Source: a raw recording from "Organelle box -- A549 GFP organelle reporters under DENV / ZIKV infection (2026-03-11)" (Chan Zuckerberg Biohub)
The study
Live A549 human lung adenocarcinoma cells, each well carrying one GFP-tagged organelle marker, were imaged in 3D every 6 h on a spinning-disk confocal in uninfected, Dengue-virus-infected and Zika-virus-infected wells.

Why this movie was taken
It is one of 9 fields of the Zika virus well D1 filmed with GFP-tagged MAP1LC3B, a marker for autophagosomes; fields from uninfected wells A1 and B1 and Dengue well C1 allow comparison. The field was not chosen for what it shows and may be uneventful. Left panel: GFP, maximum projection (may not span the cells' whole depth), gamma 0.7, brightest parts can saturate. Right panel: label-free phase of the same field, one plane, reconstructed from brightfield. Scale 0.353 µm per pixel. Only 4 frames, at 0, 6, 12 and 18 h after the first; filming began a few hours after virus was added, exact delay and dose not given. No channel reports which cells are infected. Cells can move, divide or detach unseen between frames. No correction for bleaching, drift or focus; fields of one well may overlap and are not independent replicates.

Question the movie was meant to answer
In a Zika-virus-exposed well, do the amount and distribution of the MAP1LC3B signal, and the cells' shape and number, change over 18 h or stay the same?

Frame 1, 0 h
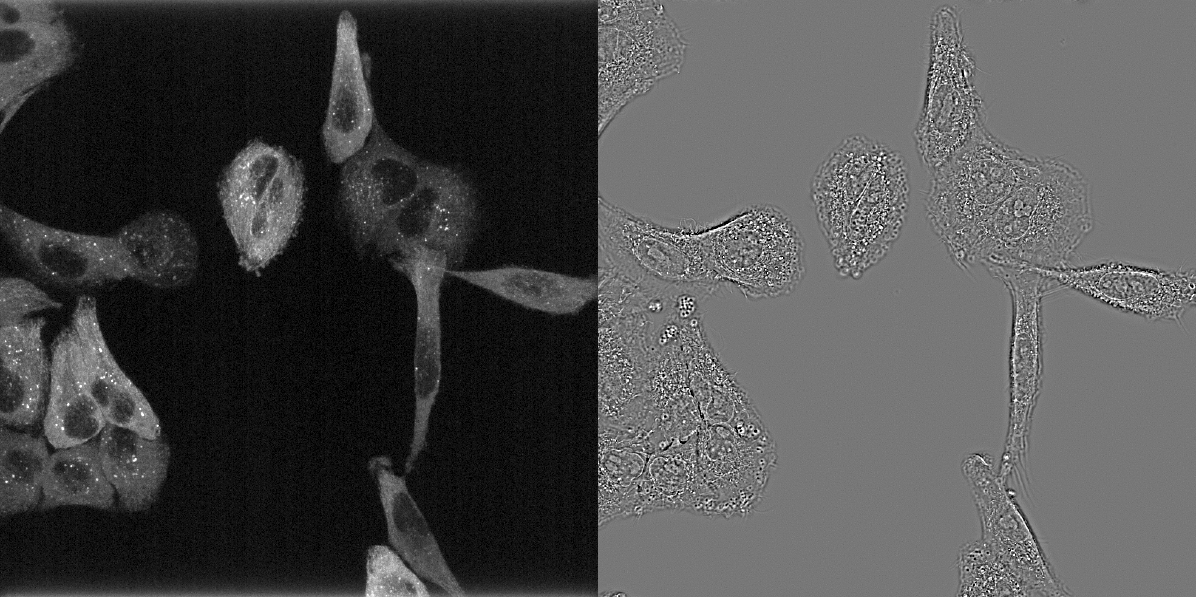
LC3B exists in two pools: a soluble form spread through the cytoplasm, and a lipidated form anchored to autophagosome membranes, which enclose cytoplasm and organelles and carry them to lysosomes for breakdown. Puncta therefore report a balance between autophagosome formation and clearance, not flux by itself, and GFP dims in acidic lysosomes. In other work, Zika remodels ER membranes for replication. Its NS4A and NS4B together promote autophagy by dampening Akt-mTOR signalling in fetal neural stem cells, although Zika activated mTOR and suppressed autophagy in neuronal and glial cells [PMC8538649]. Its protease cleaves FAM134B, which impairs ER-phagy [PMC13392929]. The effect on LC3B in A549 cells could therefore go either way. The experiment asks whether exposed A549 cells shift this balance or lose their shape and number.

A few hours into exposure, most LC3B is still soluble: it fills the cytoplasm and is lower in the nuclei, while scattered puncta, often near the nucleus, are consistent with basal autophagy. Neighbours differ in diffuse brightness, probably through reporter expression and cell thickness. Some dim cells still carry many puncta, including the broad, apparently binucleate one, whose two nuclei each have their own group and may belong to two abutting cells. The cells are mostly attached, either packed in an island or spread and spindle-shaped in open space. Round vesicles bead the island's edge, but uninfected cells carry similar ones, so they are not evidence of viral damage, and nothing here identifies an infected cell.

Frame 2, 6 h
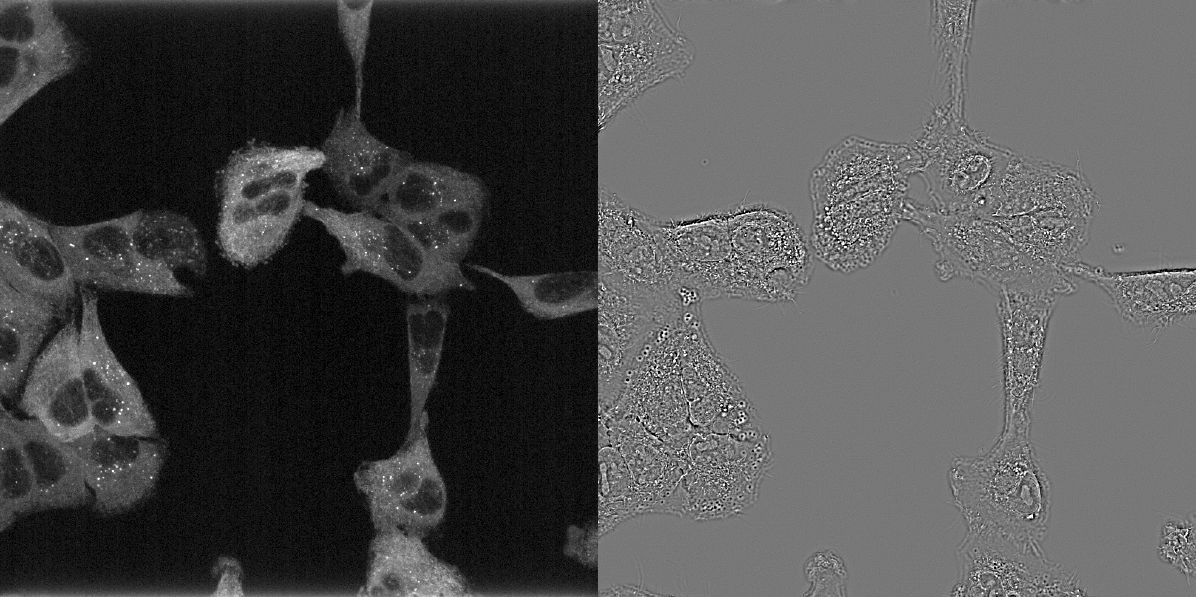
Over these 6 h the cells mainly move and reshape, with no field-wide shift of LC3B from cytoplasm to autophagosomes. The bright, isolated unit beside the central cluster has pushed a broad arm to its dim neighbour, while the spindle cell above has moved away, trailing a thin tail. Such extension and retraction probably reflects actin-driven protrusion and slow rear release, ordinary for sparse A549 cells and not specific to Zika.

Most LC3B is still soluble and nuclei remain darker. Puncta persist in most cells, but the bright unit has lost the cluster beside its nuclei and keeps smaller, scattered ones. Those autophagosomes may have matured and been quenched in lysosomes, or simply dispersed.

The broad "binucleate" cell now looks like several abutting cells, so it may have been overlapping cells, though division or immigration between frames is possible. Cells remain attached, and a few have entered at the field's edges, with no clear cytopathic effect.

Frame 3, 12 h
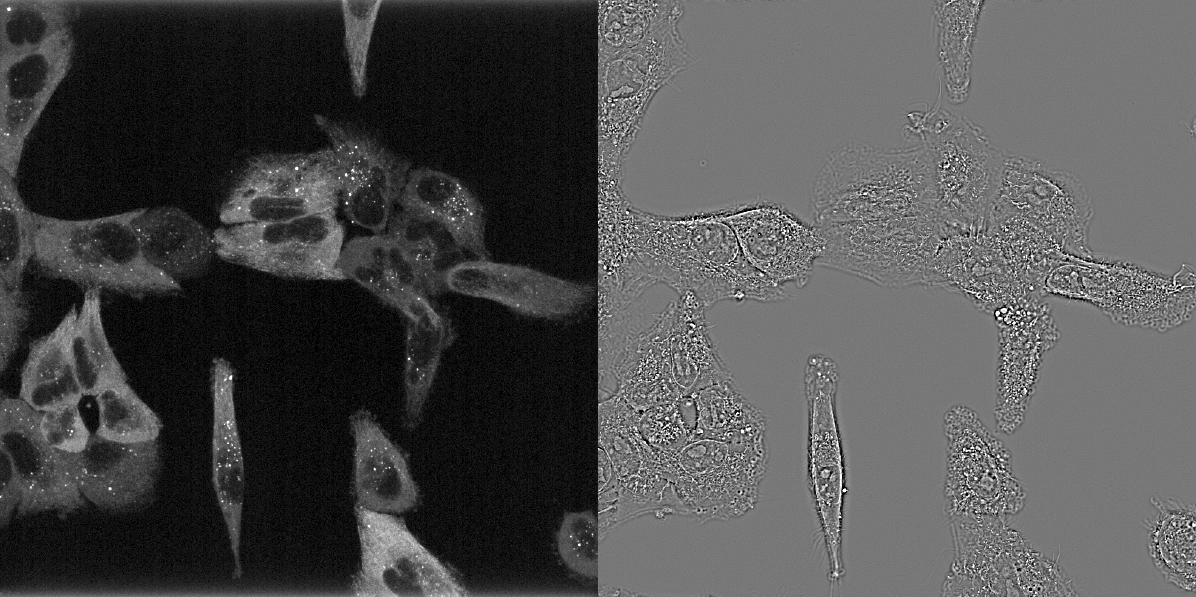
The cells still migrate and spread, with no field-wide LC3B redistribution or loss of cells. In the island's bright pair, where three or more nuclear profiles sat side by side, four smaller cell bodies now surround a gap. Total nuclear area there has not clearly grown, so stacked cells or multiple nuclei pulling apart explain this as well as an unfilmed division does. The isolated bright unit has flattened, its area rising from about 920 to 1,490 µm² while its diffuse LC3B dims by about a fifth, as expected of a thinner cell. A cleft now separates its two nuclei, so it is probably two cells; it has spread against neighbours on both sides.

Adhesions elsewhere have released: the upper spindle cell has withdrawn its tail from the cluster, and the bridging cell below has let go of its lower partner. Refractile vesicles now pack the bridging cell's upper end, where it meets the cluster, possibly early stress. A punctate spindle cell has probably crawled in from the lower edge.

Puncta have become more prominent in two cells of the central cluster, where the punctate signal is roughly three times that at 6 h, while staying sparse in their neighbours. This local accumulation could reflect more autophagosome formation, slower clearance or cell reshaping, and cannot be tied to Zika without an infection marker.

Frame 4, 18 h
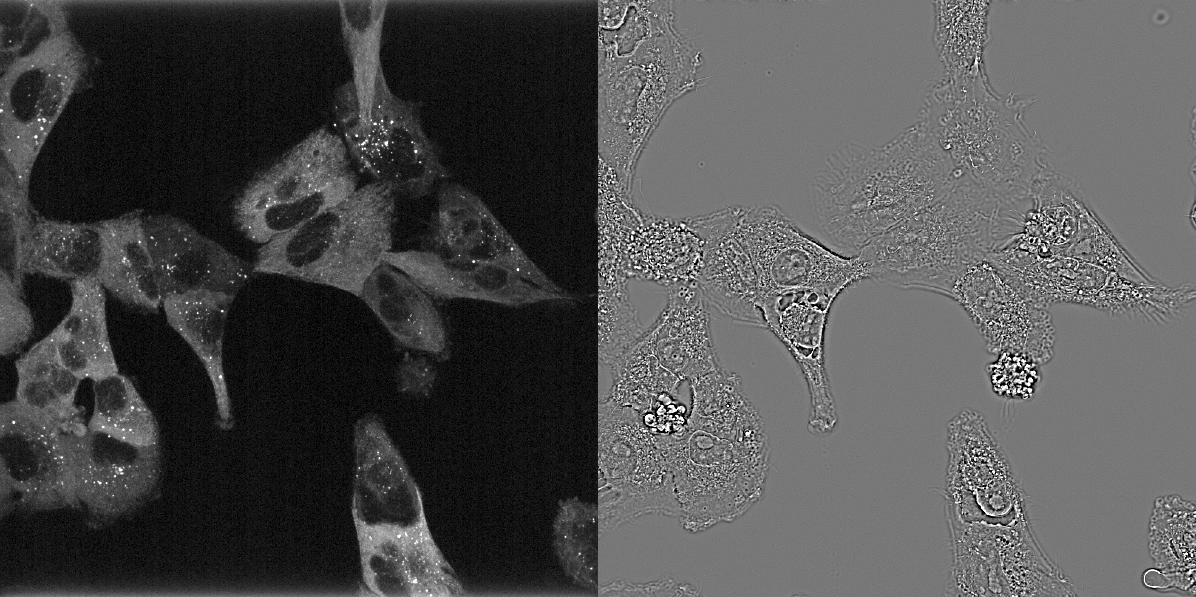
Probable cell death is the main new event. One of the four bright cells around the island's gap is gone, and a cluster of refractile blebs with scraps of GFP lies where it had been, while the gap beside it stays open. A second compact, blebbed body with weak GFP lies where the vesicle-laden bridging cell had reached, and that cell is no longer recognisable. Both fit apoptotic fragmentation, although detachment or moved debris is possible. Large vesicles also crowd the nuclei of the cluster's right-hand cell and of the spindle cell. Zika causes ER-derived vacuoles and death in other cell types [PMC9555206], but normal A549 cells survived six days of low-dose Zika in one study [PMC7349056], so these local changes cannot be assigned to infection.

LC3B puncta have built up most strongly in the dim cell at the top of the central cluster, where they are brighter, more numerous and gathered beside the nucleus. Autophagosomes are carried along microtubules toward perinuclear lysosomes, so this probably reflects increased formation or slowed clearance. The right-hand cell has instead lost much of its dense punctate group, and the bright pair stays largely diffuse, so the response remains cell-by-cell.

Most cells remain attached and motile. The upper spindle cell has extended back over the punctate cell, and the lower one has probably crawled up about 45 µm to join the cells reaching out from the island, its tail trailing. The bright pair has pivoted, with a clear boundary supporting two cells.

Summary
LC3B shifts between a soluble cytoplasmic pool and a lipidated pool on autophagosomes, so puncta reflect formation minus clearance. At 0 h most LC3B was diffuse, with scattered puncta consistent with basal autophagy and large cell-to-cell differences in brightness. Through 6 and 12 h the cells mainly crawled, extended and retracted. The isolated bright unit reached its neighbours by 6 h, had spread against them by 12 h and resolved into two probable cells, dimming as it thinned. The island's bright pair became four cell bodies around a gap, by separation of stacked cells or nuclei or by unfilmed division. Puncta rose in two cells of the central cluster at 12 h. By 18 h they were brightest beside the nucleus of its dim upper cell but had declined in the right-hand one, while the bright pair stayed diffuse. At 18 h blebbed remains had replaced one of the island's four bright cells and lay where the bridging cell had been, and large vesicles crowded a few nuclei. These suggest local stress or death, but most cells remained attached.

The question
The movie answers this partly. LC3B did not redistribute across the field: puncta per cell area stayed nearly level, and the punctate share of the signal was only about 3 to 4% throughout, its small rise at 18 h coming largely from a few cells. Three uninfected fields gave about 2 to 4%, one of them rising similarly, so the two conditions overlap. Median diffuse signal fell by about 13%, which spreading, focus or bleaching could explain. Shape changed in every interval, mostly through migration and spreading. Cell-covered area grew from about 24 to 31% of the field, so there was no collapse, but two cells were probably lost by 18 h, and edge crossing and overlap prevent a reliable count. Comparable blebbed remains and vesicle-crowded nuclei were not seen at 18 h in the three uninfected fields, which come from only two wells. That is suggestive at most: without an infection marker no change can be assigned to Zika, and puncta alone cannot give autophagic flux.

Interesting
1. One dim cell accumulated perinuclear puncta by 18 h while its bright neighbours did not. An uninfected cell in another well did the same, more strongly, over the same 18 h, so this need not involve virus. It could mean stalled clearance, increased formation or GFP aggregates. The accumulation is fairly certain, its cause is not. Bafilomycin, a tandem mCherry-GFP-LC3B reporter and staining for p62 and Zika envelope protein would separate these.

2. Large vesicles appeared beside nuclei at 18 h in the right-hand cell of the cluster and in the spindle cell that had joined the cells reaching out from the island, without obvious bright LC3B rims. They could be swollen ER, endosomes or macropinosomes, or early Zika vacuolation; in the right-hand cell a shrinking cell lying on top is also possible. I am moderately sure they are intracellular in the spindle cell, less so in the other. ER and endosome markers, dextran uptake and viral RNA staining would test this.

3. One of the four bright cells around the island's gap at 12 h was replaced by a blebbed cluster at 18 h, beside a gap that remained open. The likeliest reading is that this cell died and its fragments stayed among its neighbours; detachment with trapped debris is possible. Confidence is moderate that the cell was lost, low on how. Imaging every 10 min with annexin V, a caspase-3/7 reporter and a membrane dye would tell.

